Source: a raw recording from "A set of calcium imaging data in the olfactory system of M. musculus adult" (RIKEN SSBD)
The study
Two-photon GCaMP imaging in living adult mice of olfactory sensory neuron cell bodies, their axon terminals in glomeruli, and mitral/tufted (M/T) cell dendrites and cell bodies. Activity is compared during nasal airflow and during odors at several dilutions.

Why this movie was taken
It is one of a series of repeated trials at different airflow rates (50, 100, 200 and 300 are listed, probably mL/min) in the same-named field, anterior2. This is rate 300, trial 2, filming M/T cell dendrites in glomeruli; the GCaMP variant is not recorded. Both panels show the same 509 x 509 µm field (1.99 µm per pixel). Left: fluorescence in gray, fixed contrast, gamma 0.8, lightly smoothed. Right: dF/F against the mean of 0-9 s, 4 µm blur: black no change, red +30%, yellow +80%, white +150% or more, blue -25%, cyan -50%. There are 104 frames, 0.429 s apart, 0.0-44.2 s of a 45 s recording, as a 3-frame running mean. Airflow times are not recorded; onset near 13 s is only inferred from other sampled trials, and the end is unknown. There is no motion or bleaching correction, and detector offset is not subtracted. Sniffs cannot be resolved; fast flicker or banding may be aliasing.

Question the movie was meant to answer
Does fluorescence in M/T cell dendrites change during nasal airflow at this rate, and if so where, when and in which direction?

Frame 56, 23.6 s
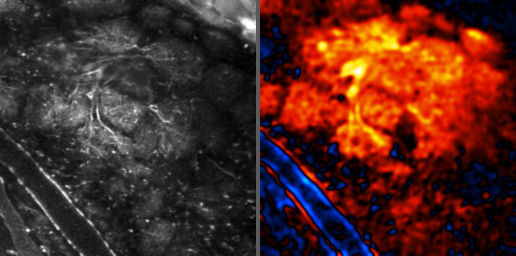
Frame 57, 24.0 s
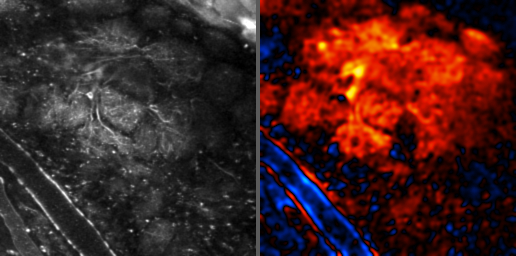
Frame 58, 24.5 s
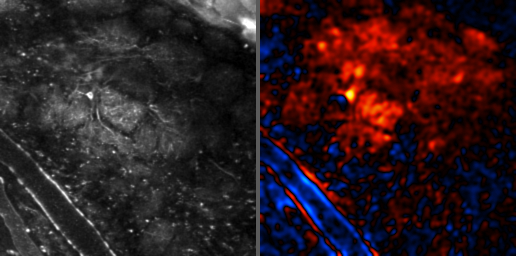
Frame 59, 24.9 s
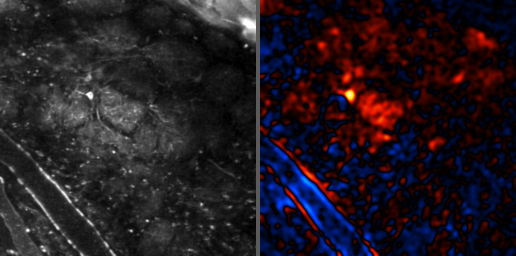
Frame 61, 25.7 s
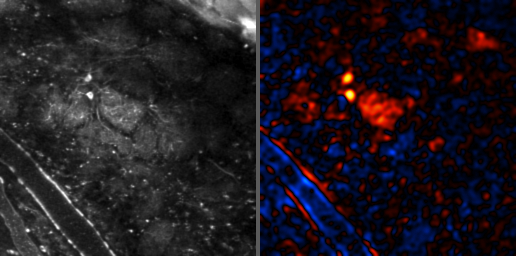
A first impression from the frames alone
Two neighbouring cell bodies become bright one after the other as the tufts fall silent. Seen: the first cell brightens from about 23.6 s and reaches about 135% near 24.9 s. The second climbs from about 45% to 95% by 25.7 s and exceeds 150% near 28.3 s while the first falls to 60%, later about 30%. Both are about 13-14 µm across and stay in place, and the first resolves into a ring with a dark centre, as a GCaMP-excluding nucleus would. Known: a small minority of juxtaglomerular neurons respond at odor offset. Inference: the staggered peaks could be a handover between cells with different offset delays, mutual inhibition, or two members of one circuit released in turn. Opposite changes in two adjacent cells are hard to explain by one focus shift, although bright dendrites may hide an earlier rise.

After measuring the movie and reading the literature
Two bulb neurons peak in fixed order
In all six air-flow recordings of one patch of a mouse's smell centre, one nerve cell peaked before its neighbour, and the second cell began only as one neighbouring input cluster went quiet, which does not look like a simple handover between the two.

What cannot be tested comes first. No inhibition, cell type, breathing or airflow time was recorded, so any mechanism is inference. It is one pair of cells in one field, with one trial each at rates 200, 100 and 50.

What is seen: two small cell bodies, 34 µm apart, peak in the same order in 6 of 6 trials, including 5 of 5 not used to find them. The lag is 3.0-3.9 s in 5 of 6. In the main movie the first peaks at 25.3 s (+178%) and the second at 29.2 s (+216%), against 2-3% noise. Subtracting local haze leaves peaks of at least 19 SD, except the second cell in the rate-100 trial (7 SD).

The first reader misread the first cell's start. It is active by 14.6 s in all six trials, with the surrounding dendrites near maximum. It is therefore a slow ON cell; at rates 200-300 it climbs again as the tufts fall. Release from inhibition cannot be its main driver.

The second cell behaves differently. Its corrected onset falls within 0.5 s of the surrounding activity dropping to 15% of peak in 5 of 6 trials. At rate 50 both move to 16.7 s, from about 24.5 s. That favours local silence over air stopping, but airflow probably lasting to about 24 s is inferred. The rate-100 trial goes against a whole-field rule: the field is quiet at 17.6 s, yet the cell waits until 24.9 s and responds weakly. The left glomerulus, quiet at 24.0 s, would explain it, but I chose that glomerulus afterwards. Excluding the rate-50 trial, a plain response to air ending fits as well.

A handover is unlikely. The second cell is already rising, at +47 to +97%, when the first peaks in 4 of 4 trials at rates 200-300, and in the rate-100 trial the first falls without the second firing.

Could processing have made it? The running mean blurs by about 0.4 s, and clipping lowers amplitudes. There is no projection through depth, and a dendrite can overlap a cell, which is why haze was subtracted. Movement is real (lower-field correlation 0.76 at 20 s in the main movie) but largely gone at the second peak, and small at rate 50, where the order persists.

A link from the second cell to the large glomerulus looked convincing and failed at rate 50.

Nearest opened paper: PMC3578271, which reports offset and rebound responses in juxtaglomerular cells. What remains is the repeated order under airflow and the early shift at rate 50. The likely source paper could not be read. Next: record airflow and breathing, repeat low-rate trials, identify the cells and block GABA-A receptors.

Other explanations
1) Handover or mutual inhibition: about 0.07. Against: C2 rises before C1 peaks in 4 of 4 trials at rates 200-300; in 100_2 C1 falls without C2 firing. Pre-stimulus C1-C2 correlation -0.13 to +0.29, not clearly negative. Not against it: in 50_3 C2 does rise as C1 leaves its plateau.
2) Delayed excitation, slow integration or persistent firing without inhibition: about 0.3. Fits C1's slow early rise. For C2, its delay from airflow onset varies from about 3.5 s (50_3) to about 11 s (others), against a fixed delay.
3) Stimulus-offset response to the air itself ending: about 0.08. Fits 5 of 6 C2 onsets (24.5-24.9 s), including 100_2, better than whole-field fall does; only 50_3 (16.7 s) speaks against, and airflow timing is not recorded.
4) Focus or brain movement: about 0.03. Movement is real: lower-field correlation falls to 0.76 at 20 s in 300_2 and in-plane shift reaches about 0.5 px. It is 0.974 near C2's peak, and at least 0.979 throughout 50_3, which has the same order. Static puncta medians stay 0.88-1.0 (largest 1.25) at 25.3 and 28.7 s. No static marker exists.
5) Unmasking by fading dendrites: true for part of C1's early phase, not for peaks of 19 SD or more after haze subtraction.
6) Sniff or arousal after the stimulus: about 0.02; no trace to test it.

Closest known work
Nearest: PMC3578271 (opened). Same: in vivo two-photon juxtaglomerular cells, offset responses (3% of responding cells), inhibited cells of which 4 of 7 rebounded; longer stimuli shifted the offset latency. Different: odour pulses of typically 2 s and synthetic dyes; no fixed-order pair under airflow in the passages read.
PMC7304284 (opened in part): cites Liu et al. 2013 for short-axon-cell GABA/dopamine giving inhibition then rebound in external tufted cells. Candidate mechanism only; Liu 2013 (PMC3727441) was unavailable.
PMC6620393 (opened in part): rebound in external tufted cells and inhibition of vasopressin tufted cells, in slices.
PMC6597857 (opened in part): inhalation-linked suppression, including by clean air.
PMC13116878 (opened in part): summarises airflow responses in Iwata 2017.
PMC12506969 (opened in part): airflow discrimination and bulb inhibition.
PMC3610170 (opened in part): apparent offset responses from sniff bursts, a rival.
PMC6596515 (airflow patterns, 2017): unavailable.
Left as new: the repeated two-cell order, and C2's onset moving early with local adaptation (1 trial).

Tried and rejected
C2 as a tufted cell of the large central glomerulus: regression at rate 300 paints that glomerulus and a linking process, and the pattern repeats across rates 200-300 (r 0.79-0.94), but at rate 50 it inverts (r about -0.7), C2 reaches +95% with the glomerulus near zero, and fast correlations are only -0.19 to +0.35. Probably shared slow decay.
Release as the cause of C1's first rise: rejected.
Whole-field silence as sufficient for C2: fails in 100_2.
Field search: C1 and C2 are the two strongest late spots in all three rate-300 trials; 12 weaker late spots exist, mainly in the central glomerulus and upper right.
Averaging: a 3-frame running mean blurs times by about 0.4 s and cannot make a 3 s lag.

